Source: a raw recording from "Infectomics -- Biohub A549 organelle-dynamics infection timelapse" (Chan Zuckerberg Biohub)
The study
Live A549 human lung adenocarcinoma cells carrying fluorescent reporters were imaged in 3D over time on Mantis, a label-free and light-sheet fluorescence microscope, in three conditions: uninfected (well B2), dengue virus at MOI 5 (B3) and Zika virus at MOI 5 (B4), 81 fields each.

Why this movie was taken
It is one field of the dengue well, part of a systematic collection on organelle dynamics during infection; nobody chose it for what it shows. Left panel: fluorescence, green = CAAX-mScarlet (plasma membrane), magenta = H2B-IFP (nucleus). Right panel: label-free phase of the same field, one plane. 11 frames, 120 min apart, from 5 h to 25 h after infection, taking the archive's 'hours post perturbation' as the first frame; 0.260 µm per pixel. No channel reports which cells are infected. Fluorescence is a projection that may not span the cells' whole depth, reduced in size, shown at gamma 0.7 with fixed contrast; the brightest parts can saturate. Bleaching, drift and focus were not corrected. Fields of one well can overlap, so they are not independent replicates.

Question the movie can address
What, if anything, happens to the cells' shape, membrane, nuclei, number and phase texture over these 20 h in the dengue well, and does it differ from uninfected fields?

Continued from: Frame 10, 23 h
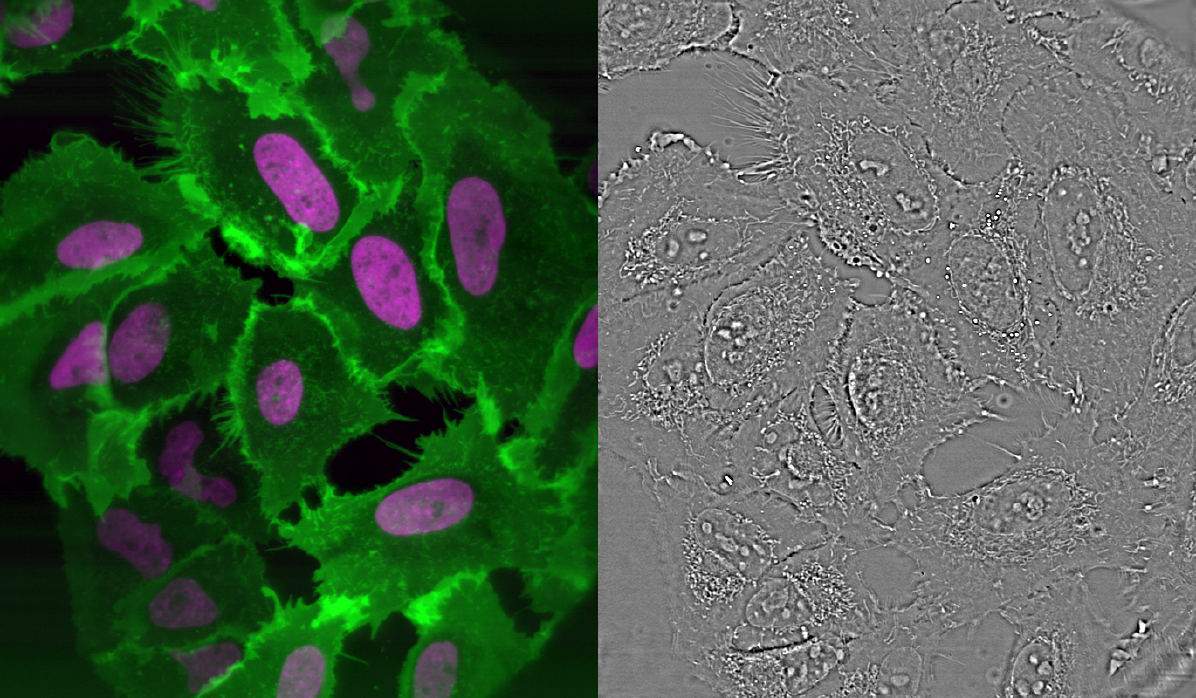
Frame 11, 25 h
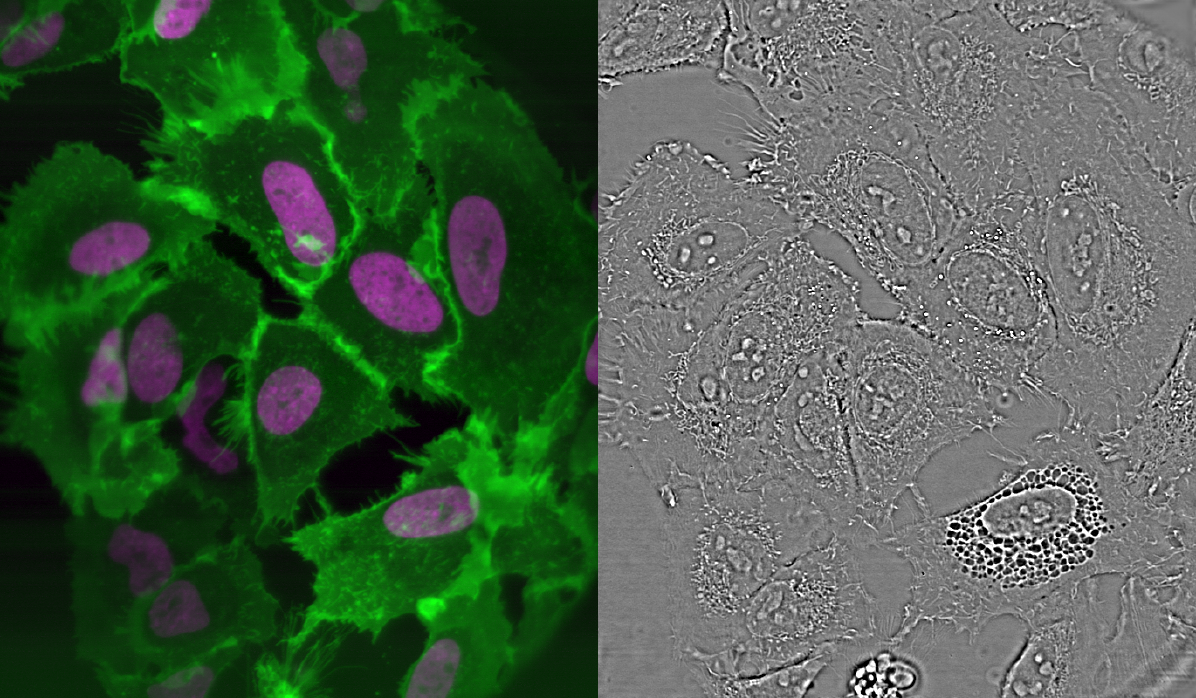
The elongated cell has developed severe cytoplasmic vacuolation within two hours. At 23 h its cytoplasm was granular; now tightly packed vacuoles, mostly 1 to 2 µm wide, surround the nucleus in phase over about 45 by 33 µm. They are dark where dense nucleoli are bright, so their contents are probably watery, which argues against lipid droplets. The nucleus remains oval with its nucleoli, and the cell stays spread and ruffled, so it is stressed but not visibly dead. Swollen ER is plausible: Zika causes ER-derived vacuolation in other cells (PMC6971992), and dengue activates ER-stress signalling in A549 cells by 24 h (PMC2045667). Swollen endosomes or macropinosomes are alternatives, although CAAX-mScarlet does not clearly outline the vacuoles.

Below it, one daughter of the lower-edge division has probably rounded into a refractile, blebbed or vacuolated body with radiating retraction fibres; its H2B signal is no longer visible there, though the field edge cuts the body. Death is probable, as another mitosis only about eight hours after division is unlikely.

The strand between the lower pair of daughters is no longer evident, so abscission may have occurred. The dumbbell nucleus has stretched into a crescent beside the central cell's lower left neighbour, while the weak-H2B nucleus keeps its smaller part on a thin neck.

These late, local changes could be dengue cytopathology, but most cells look ordinary, and infection labelling is needed.

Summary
These A549 cells form a motile epithelial layer. Protruding membrane, adhesion and contractility set each cell's shape, while division adds cells. From 5 to 13 h, cells ruffled, migrated and remade contacts; the elongated cell moved its active edge from its lower end to the open gap between 11 and 13 h and had filled most of it by 15 h. Gaps closed and reopened locally, with retraction fibres showing where adhesions outlasted withdrawal.

Four divisions are probable: the large left cell between 7 and 9 h, the lower-edge cell between 13 and 17 h, and two lower left neighbours between 19 and 21 h. Cleavage was never caught, but clumped chromatin at 15 h, paired small nuclei at 21 h, a probable intercellular bridge lasting from 21 to 23 h, then respreading, support them. Most nuclei stayed smooth with clear nucleoli. At 25 h, the elongated cell's cytoplasm had filled with vacuoles around an intact nucleus, and a lower-edge daughter had rounded into a refractile body, probably dying.

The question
The movie answers partly. Shape and membrane changed throughout, mostly through ordinary migration and contact remodelling. Visible nuclei rose from about 12 to 18, through probable divisions and migration across the field edges. A few nuclei became lobed or bent (19, 23 and 25 h). Phase texture changed clearly only at 25 h, with massive vacuolation in one cell and a refractile rounded neighbour; granules in the lower left cluster changed little.

Three uninfected fields over the same hours also show ruffling, gap closure, divisions, lobed nuclei, a nucleus with a small attached body and occasional refractile masses, so none of these marks dengue. What they lack is the foam of dark vacuoles around an intact nucleus. A second dengue field shows it at 25 h in at least two cells that were not vacuolated at 23 h; one Zika field instead shows blebbing, refractile cells from 21 h without this foam. Vacuolation is thus the one difference from uninfected fields found here. With one well per condition, few fields and no infection marker, it cannot be pinned on dengue, and the vacuolated cell's later fate is unknown.

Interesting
The vacuoles appeared within two hours, while the nucleus and ruffling edge looked intact. They could be swollen ER, endosomes or macropinosomes; their low density argues against lipid. Onset in the same interval in two dengue fields fits a shared stage of infection, but also a disturbance of that well. I am confident of the vacuolation, not its cause. ER and endosome markers, dextran uptake, dengue NS3 or dsRNA staining, replicate wells and frequency counts in all three conditions would test this.

Two neighbours with similarly weak H2B divided in the same interval (19 to 21 h). They could be sisters inheriting similar cell-cycle timing and reporter expression; I am moderately confident. Longer lineage tracking with a FUCCI reporter could test it, and infection staining could show whether infected cells cycle.

One new daughter's nucleus went from dumbbell (23 h) to crescent (25 h), and the weak-H2B upper nucleus kept a small part joined by a thin neck from 19 to 25 h. These could reflect faulty envelope reassembly, squeezing by neighbours or nuclear budding. I am sure of the shapes, unsure of the cause. Lamin and centromere labels with faster 3D imaging would separate these.

